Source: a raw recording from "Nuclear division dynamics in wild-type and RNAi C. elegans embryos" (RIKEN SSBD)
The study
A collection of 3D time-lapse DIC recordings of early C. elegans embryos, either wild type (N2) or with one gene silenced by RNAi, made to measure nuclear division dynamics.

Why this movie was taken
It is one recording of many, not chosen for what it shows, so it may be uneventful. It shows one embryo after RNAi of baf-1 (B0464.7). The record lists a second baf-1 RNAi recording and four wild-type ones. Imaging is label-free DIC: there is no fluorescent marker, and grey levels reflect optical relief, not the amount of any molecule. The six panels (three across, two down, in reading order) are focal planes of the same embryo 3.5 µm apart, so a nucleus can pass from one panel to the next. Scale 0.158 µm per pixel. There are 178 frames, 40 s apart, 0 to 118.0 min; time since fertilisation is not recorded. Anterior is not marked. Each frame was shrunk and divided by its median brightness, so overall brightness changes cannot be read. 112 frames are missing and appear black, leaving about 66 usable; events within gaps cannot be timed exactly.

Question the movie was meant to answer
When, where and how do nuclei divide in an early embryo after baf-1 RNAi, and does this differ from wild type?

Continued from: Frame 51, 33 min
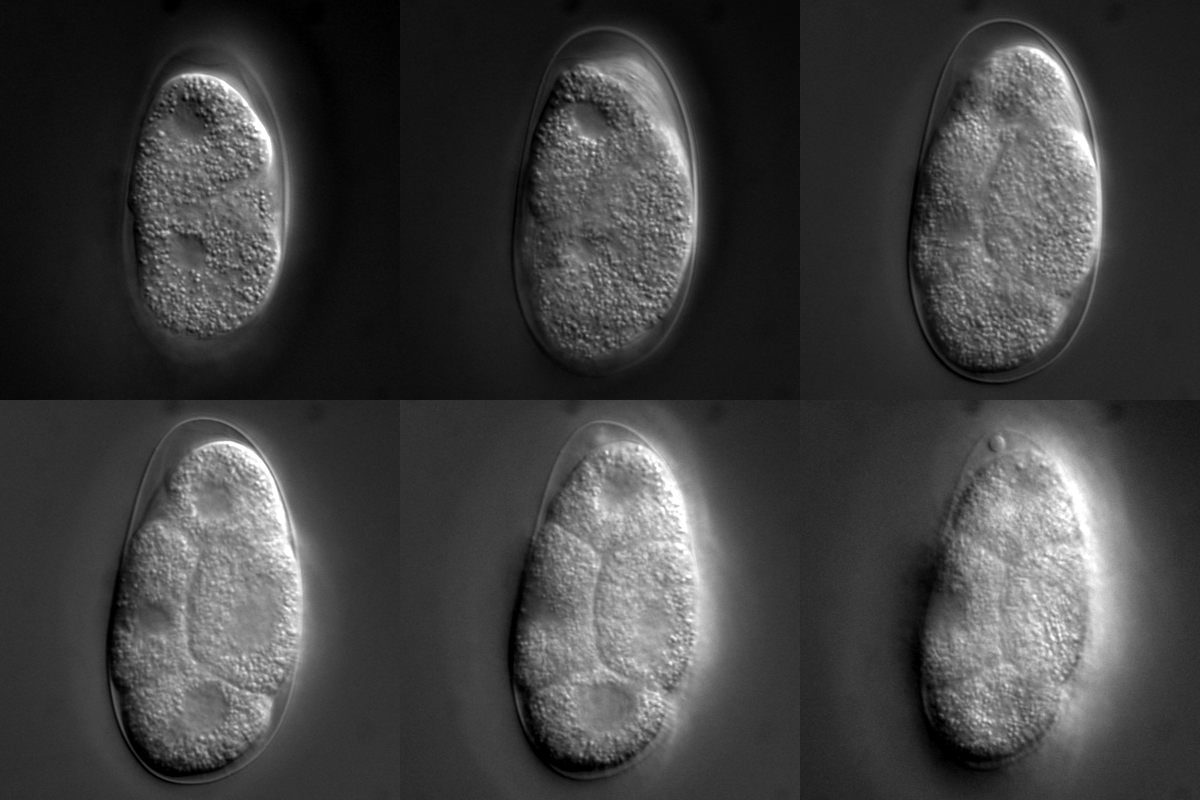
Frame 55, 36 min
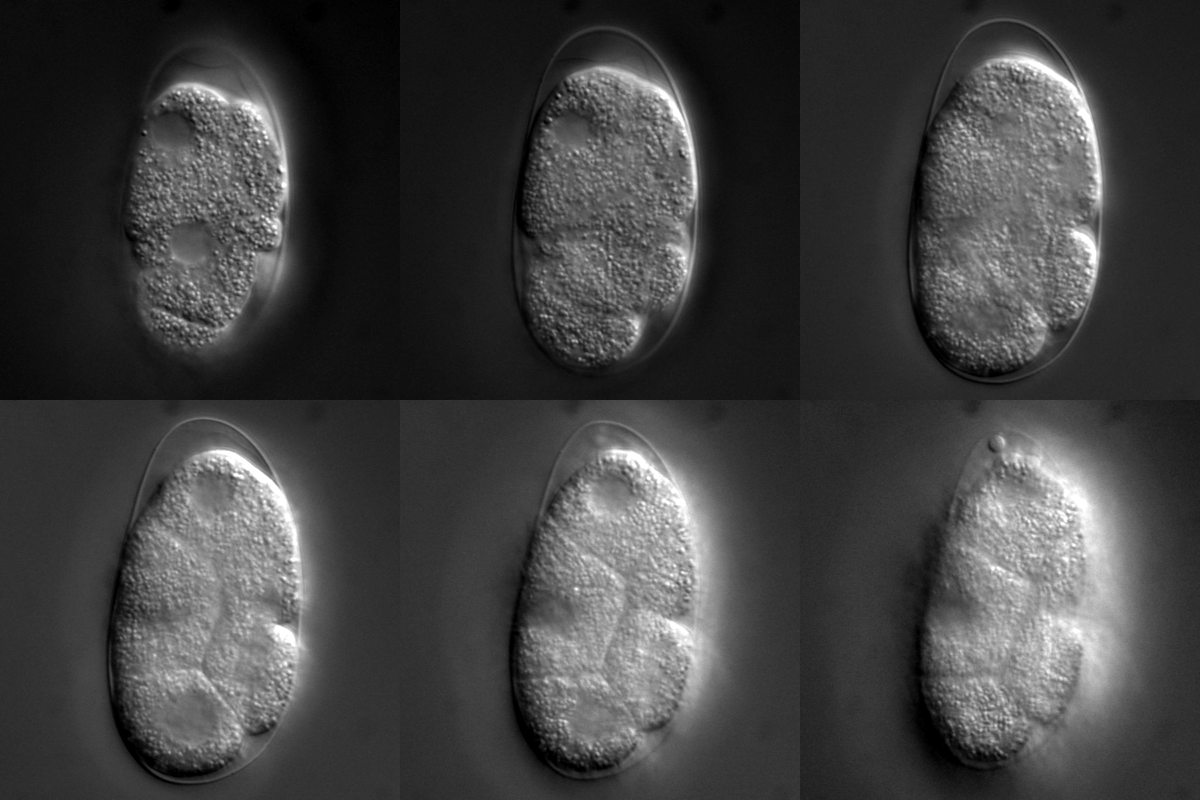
EMS is now dividing along the anterior–posterior axis, and the AB daughters have rebuilt their nuclei. EMS's border with the ABp daughter is bowed at 33 min and straightens by 35 min, probably as its spindle elongates. By 36 min a deep cleft cuts EMS's outer edge, separating a rounded posterior cell beside P2, presumably E, from an anterior MS. This orientation suggests that P2's Wnt/Src signalling to the spindle still works; full closure is not visible.

At one face, the nuclei of the ABa and ABp daughters swell from small, soft patches into larger, smooth discs, probably through import. The opposite ABa daughter also has a rounded nucleus, while its ABp counterpart remains blurred. At least three AB nuclei have thus reassembled without gross deformity, so baf-1 depletion may be partial.

P2 keeps a large, bounded nucleus that shifts only slightly in depth, back toward the face that shows these AB discs. Clefts open around P2 as it rounds and E pulls away, and its division still lags EMS's, as in wild type.

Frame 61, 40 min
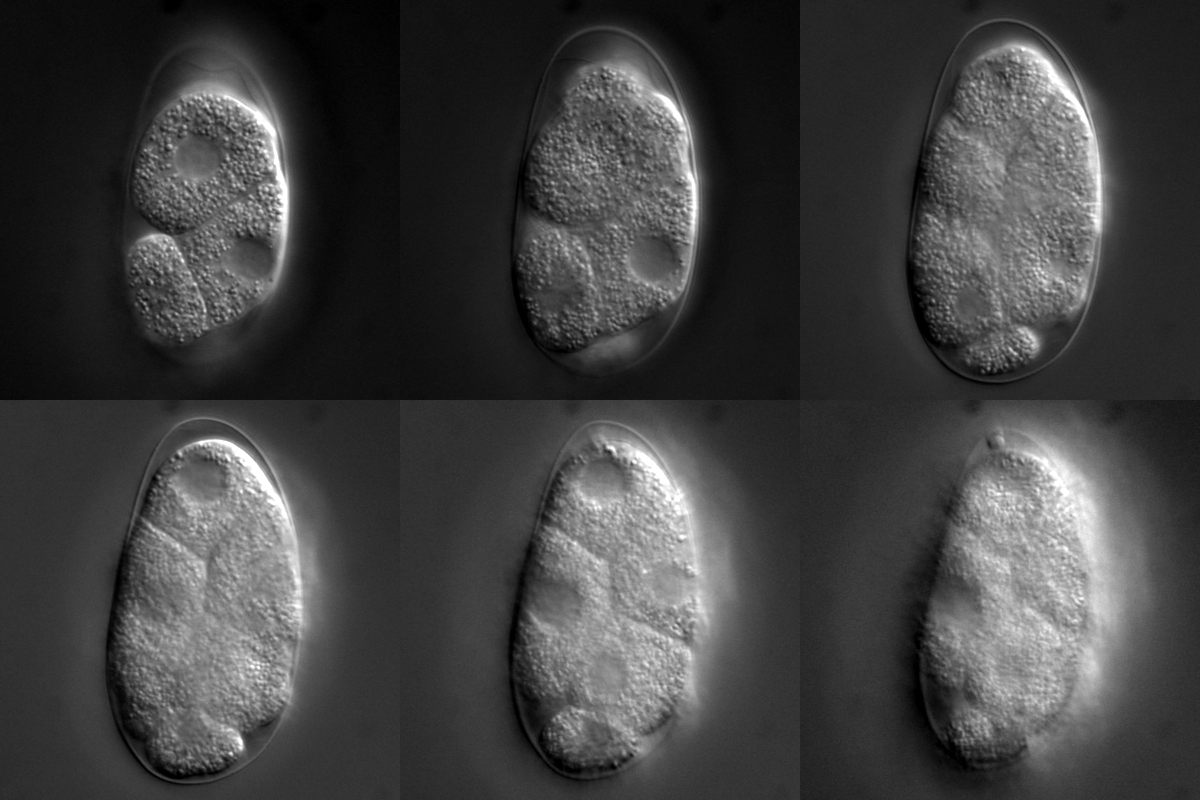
P2 has now divided unequally, giving an eight-cell embryo. Its nucleus loses its sharp edge by 37 min, consistent with envelope breakdown. By 39 min a small cell sits at the posterior tip, presumably P3, beside a larger rounded one, presumably C; anaphase falls in the gap. The size difference fits continued PAR polarity in the germline lineage. P2 follows EMS by a few minutes, so lineage asynchrony still looks near normal.

EMS has also finished dividing: a continuous border separates MS from E, and each holds a recognisable nucleus.

The embryo probably rolls about its long axis inside the shell between 37 and 39 min. AB nuclei at one face shift together across it while MS and E move from the edge toward the opposite face; local cell rearrangement may contribute.

The AB nuclei are large, smooth discs, and MS and E nuclei look rounded. Those in C and P3 are still soft and too young to judge, so no baf-1 reassembly defect is evident.

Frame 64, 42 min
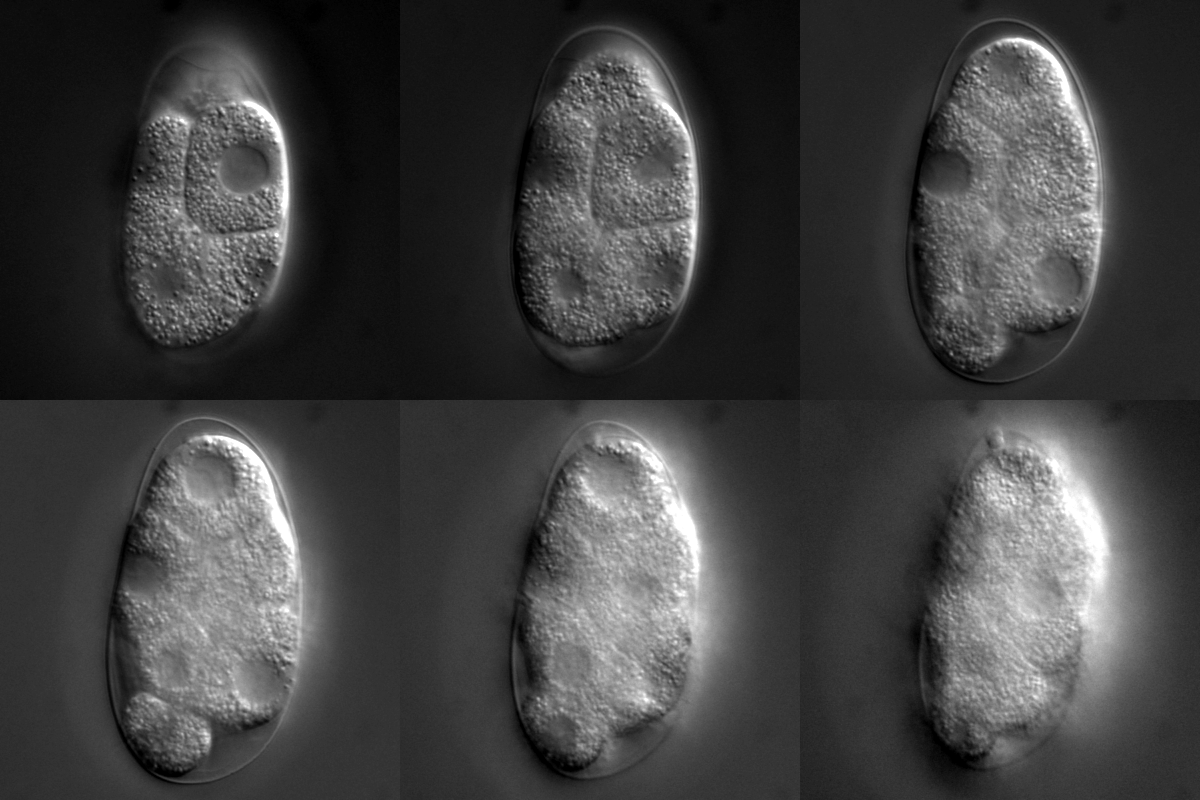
The eight-cell embryo keeps rolling about its long axis inside the shell, without any new division. The AB nucleus nearest one face has moved about 2 µm across it by 41 min and a further 5 µm by 42 min, so the turning speeds up rather than coming in a single jump. The nucleus at the leading edge sinks into deeper planes, those on the opposite side rise, and P3 swings the other way with the deeper cells. The most anterior nucleus, near the roll axis, barely moves. This coordinated circulation strengthens the earlier roll interpretation over local cell rearrangement. The small body at the anterior shell stays put, so the cells turn relative to the shell.

Wild-type embryos recorded the same way roll at this stage too, so the turning is not a sign of baf-1 loss. Chiral flows of cortical actomyosin during the AB divisions, shown in other work (PMC7394549), could contribute, though passive slippage is possible and nothing here reports force. One nucleus leaves clear view where the roll would carry it deeper, so its disappearance is not evidence of envelope breakdown.

The larger nuclei still in view remain smooth and bounded, consistent with interphase and showing no gross baf-1 defect. P3's nucleus is too soft to judge.

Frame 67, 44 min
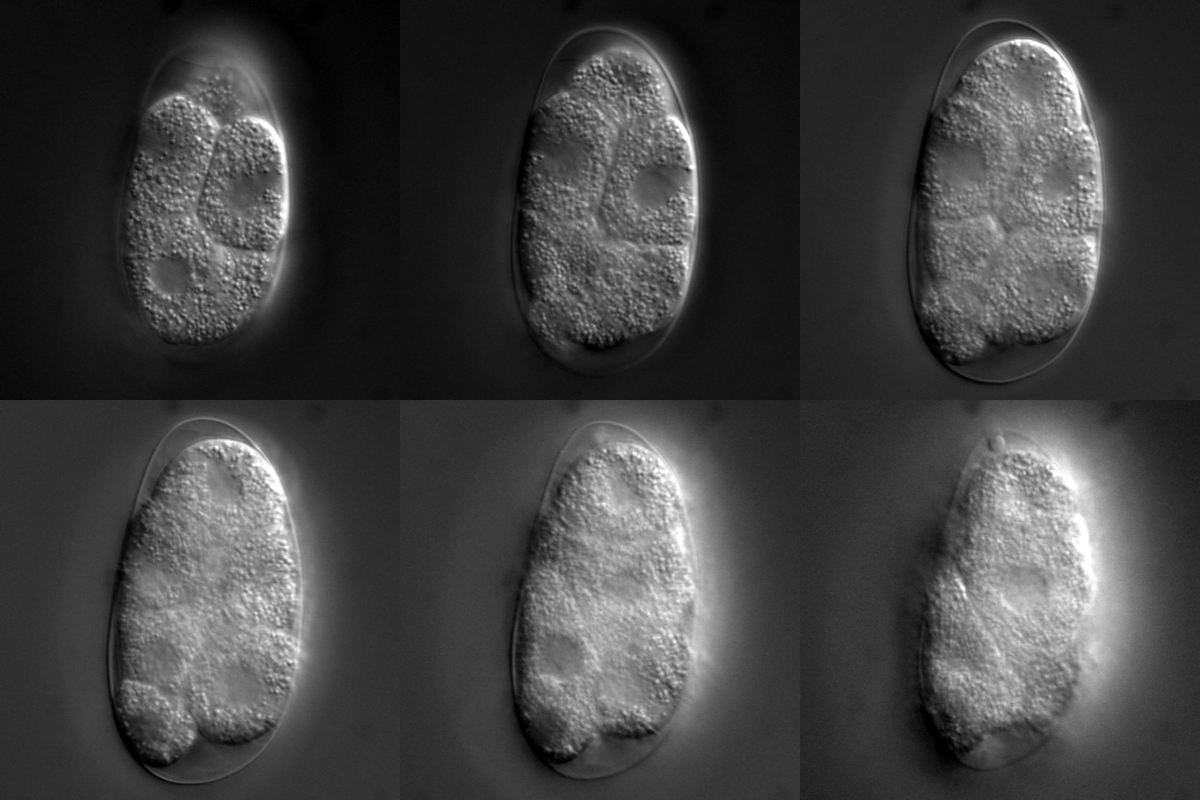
The four AB granddaughters are probably starting to enter mitosis while the embryo continues its slow roll in the shell. One AB nucleus near the imaged face was a large, sharply bounded disc at 42 min; by 44 min only a smaller, soft-edged clear area remains across several planes, consistent with envelope breakdown. Its neighbour across the border and an anterior AB nucleus also blur. Their cells look rounder, with a deeper cleft and an oblique, bowed border, as rising mitotic cortical tension would produce. The roll moves some nuclei through focus, so breakdown in each cell is not certain.

Nuclei on one side rise toward that face and those opposite sink, as before. The posterior nucleus at the near face, which can be followed back to C, stays crisp, as do deeper nuclei presumably in E and MS, so the softening is not simply a focus effect. Synchronous AB entry about 15 minutes after the previous one, ahead of MS, E and C, fits the wild-type order. No spindle or furrow is visible yet.

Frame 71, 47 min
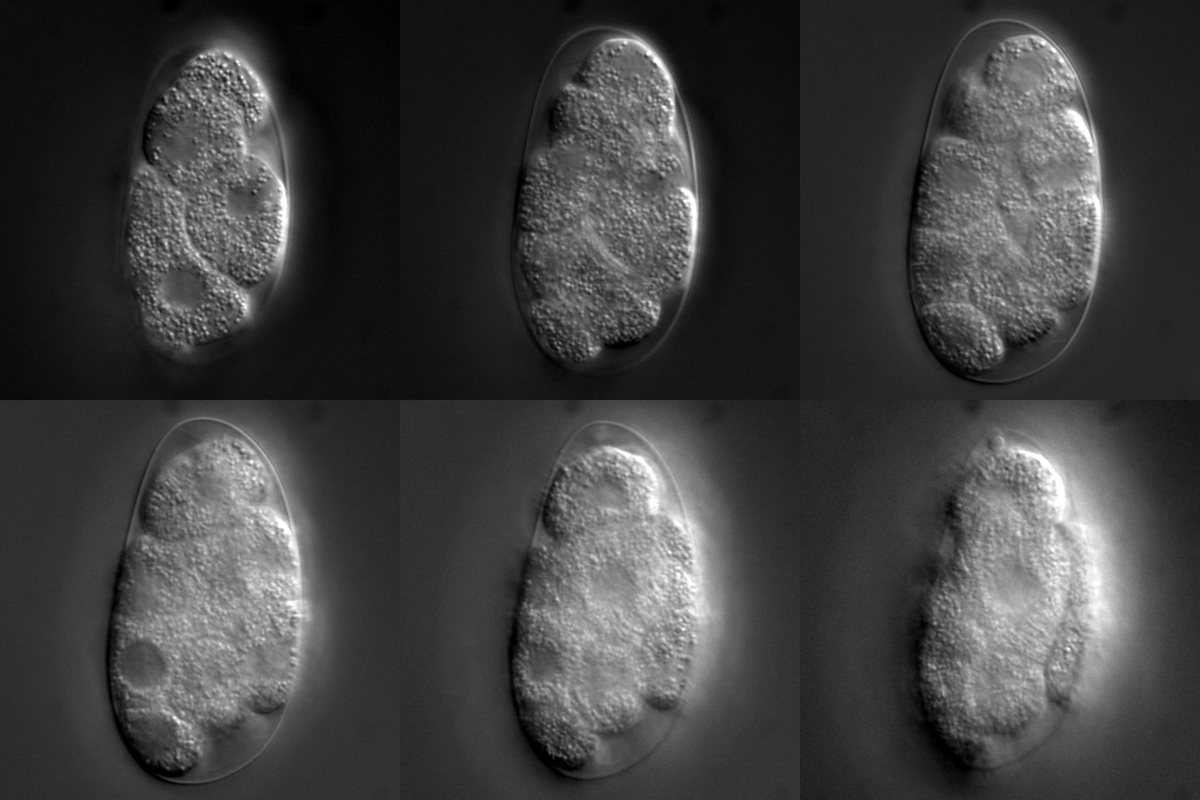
The AB granddaughters have gone through anaphase and are cleaving, taking the embryo toward the 12-cell stage and confirming the mitotic entry suspected at 44 min. The large AB cells near the imaged face are now cut by new clefts into smaller, rounded lobes, and one presumed daughter pushes forward into the anterior eggshell gap. Small, soft clear areas lie in several of these lobes at different depths, probably young nuclei or spindle poles. Anaphase itself was missed, and I cannot count eight closed AB daughters.

The other lineages lag, as in wild type. C keeps its large, crisp nucleus at the posterior end of the imaged face, and another bounded nucleus, presumably E's, remains on the flank just anterior to P3. C's nucleus has crept only about 2 µm since 44 min, so the roll has slowed.

So a third round of AB division proceeds without a gross baf-1 block. The new nuclei are too young to judge for misshapen reassembly, and DNA bridges would remain invisible.

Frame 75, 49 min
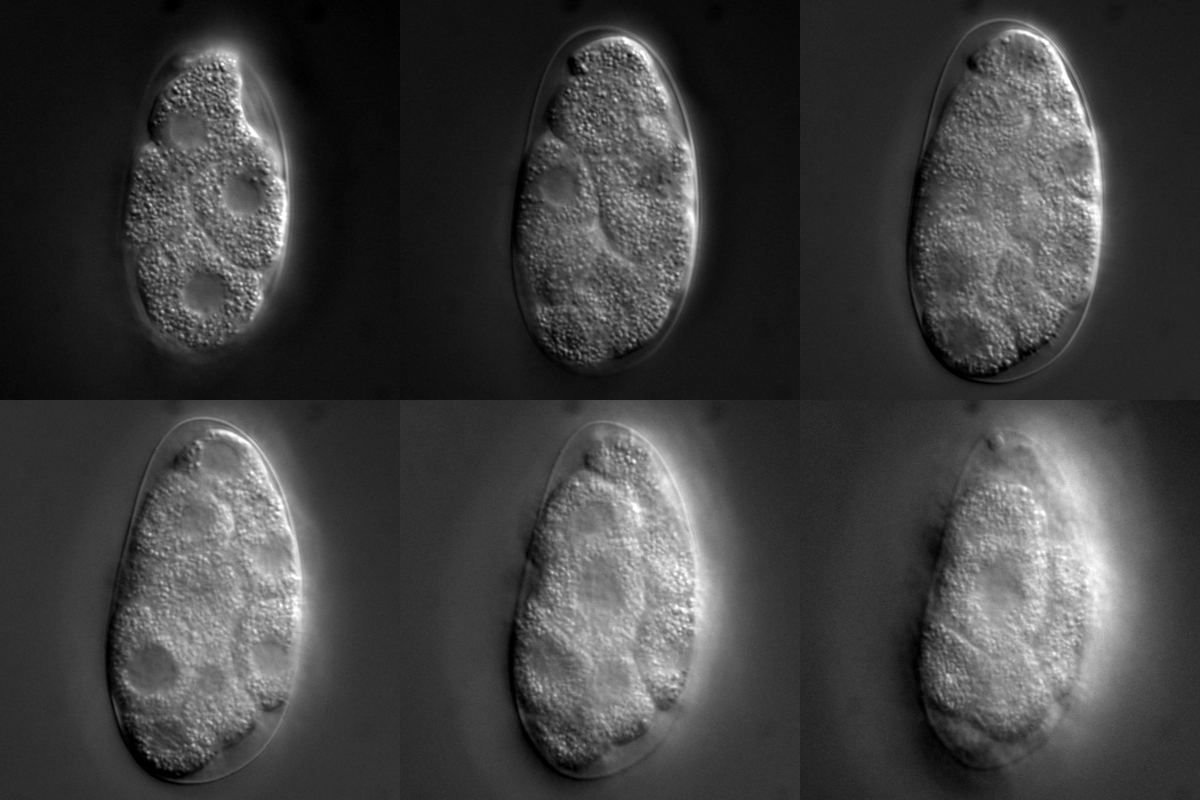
The AB daughters have finished dividing and are rebuilding interphase nuclei, so the embryo is now at about the 12-cell stage. Lobes that held small, blurred patches at 47 min contain larger, rounded, granule-free nuclei by 49 min, two of them in the plane nearest the imaged face. Others lie at middle and deeper planes, and I can follow about ten nuclei overall. Nuclear import probably swells them. Each seems to sit singly in its cell without gross lobing, so a third AB round still gives no clear sign of a baf-1 defect, although bridges and small fragments remain undetectable.

The cells also compact: clefts flatten, P3 spreads against its neighbours, and the deepest anterior cell draws back from the shell, as falling post-mitotic tension and adhesion would produce. A small granular body now beside the most anterior cell is possibly the second polar body.

C at the near face, E on the posterior flank and presumably MS deeper at mid-embryo each keep a large, bounded nucleus, so these cells are still in interphase, lagging AB as in wild type.

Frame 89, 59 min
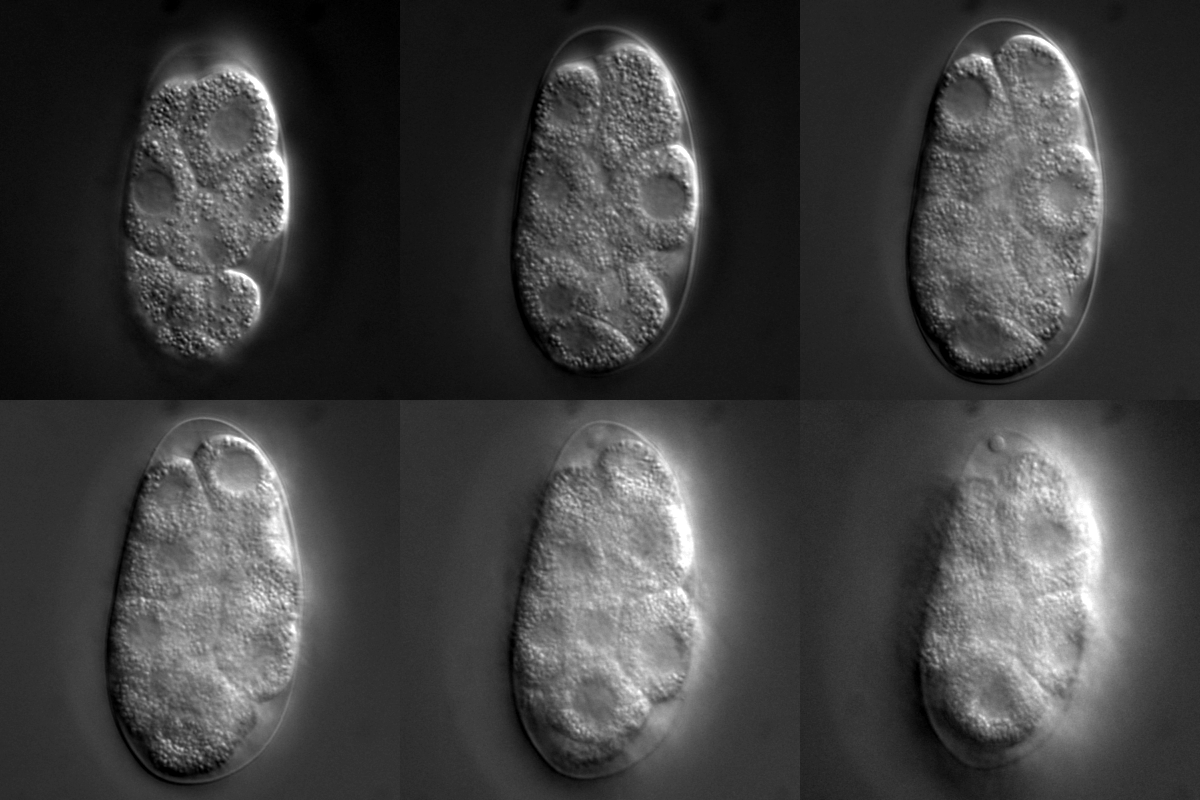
The MS, E and C lineages have probably divided in turn, taking the embryo toward the 15-cell stage. Two large nuclei in the deeper planes are bounded at 49 min; the mid-embryo one, presumably MS, is already broad and soft by 51 min, and the posterior flank one, presumably E, is crisp at 51 min but only a broad clear area by 53 min. That fits MS entering mitosis just ahead of E. C's large nucleus at the opposite face, beside P3, persists to 53 min and then disappears. By 59 min a deep cleft and rounded lobe mark its cell, with two clear patches just beneath, probably daughter nuclei. Anaphases fell in gaps.

AB nuclei have enlarged and stay bounded, consistent with late interphase before their next division. P3 seems undivided, as expected for the slow germline lineage.

AB nuclei again move across the near face and deeper on one side, so the roll continues slowly. Nuclear outlines remain smooth, giving no gross baf-1 defect; DIC still cannot exclude bridges.

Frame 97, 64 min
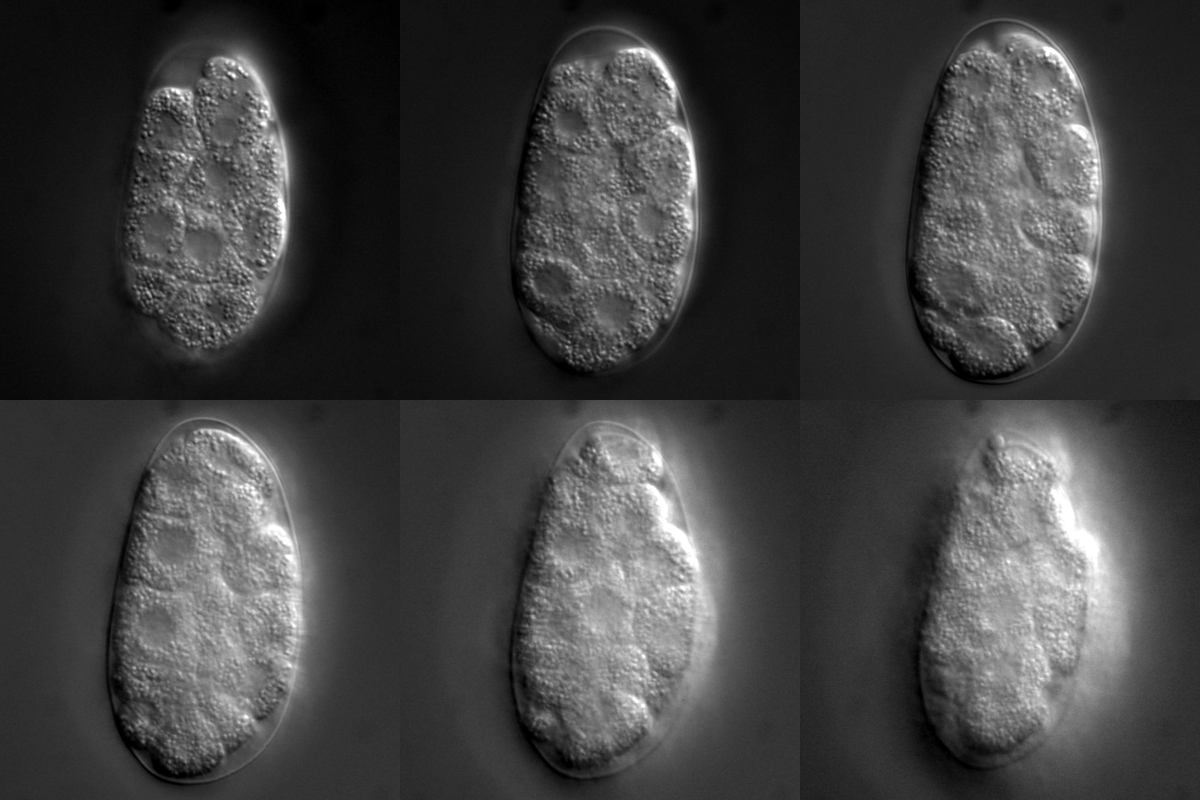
The AB lineage has probably gone through its fourth round of division, taking the embryo toward the 24-cell stage. Several large AB nuclei lose their sharp outlines by 61 min, including one on the flank and one at the deep face, consistent with envelope breakdown. By 64 min, smaller cells with compact clear areas fill the near face, and new clefts cut the flank. A small anterior cell has pushed up to the polar body. Anaphase fell between frames, so sister pairs cannot be assigned. Entry about 17 minutes after the previous AB round suggests only the usual modest cycle lengthening.

Two posterior cells beside P3 each show a nucleus by 61 min, and two larger, rounded nuclei lie there at 64 min, supporting the suggested C division. P3's clear area narrows and elongates, perhaps an approach to mitosis, but P3 remains undivided.

The new AB nuclei are small and soft, too young to judge for baf-1 defects; the rounder posterior nuclei show no gross deformity.

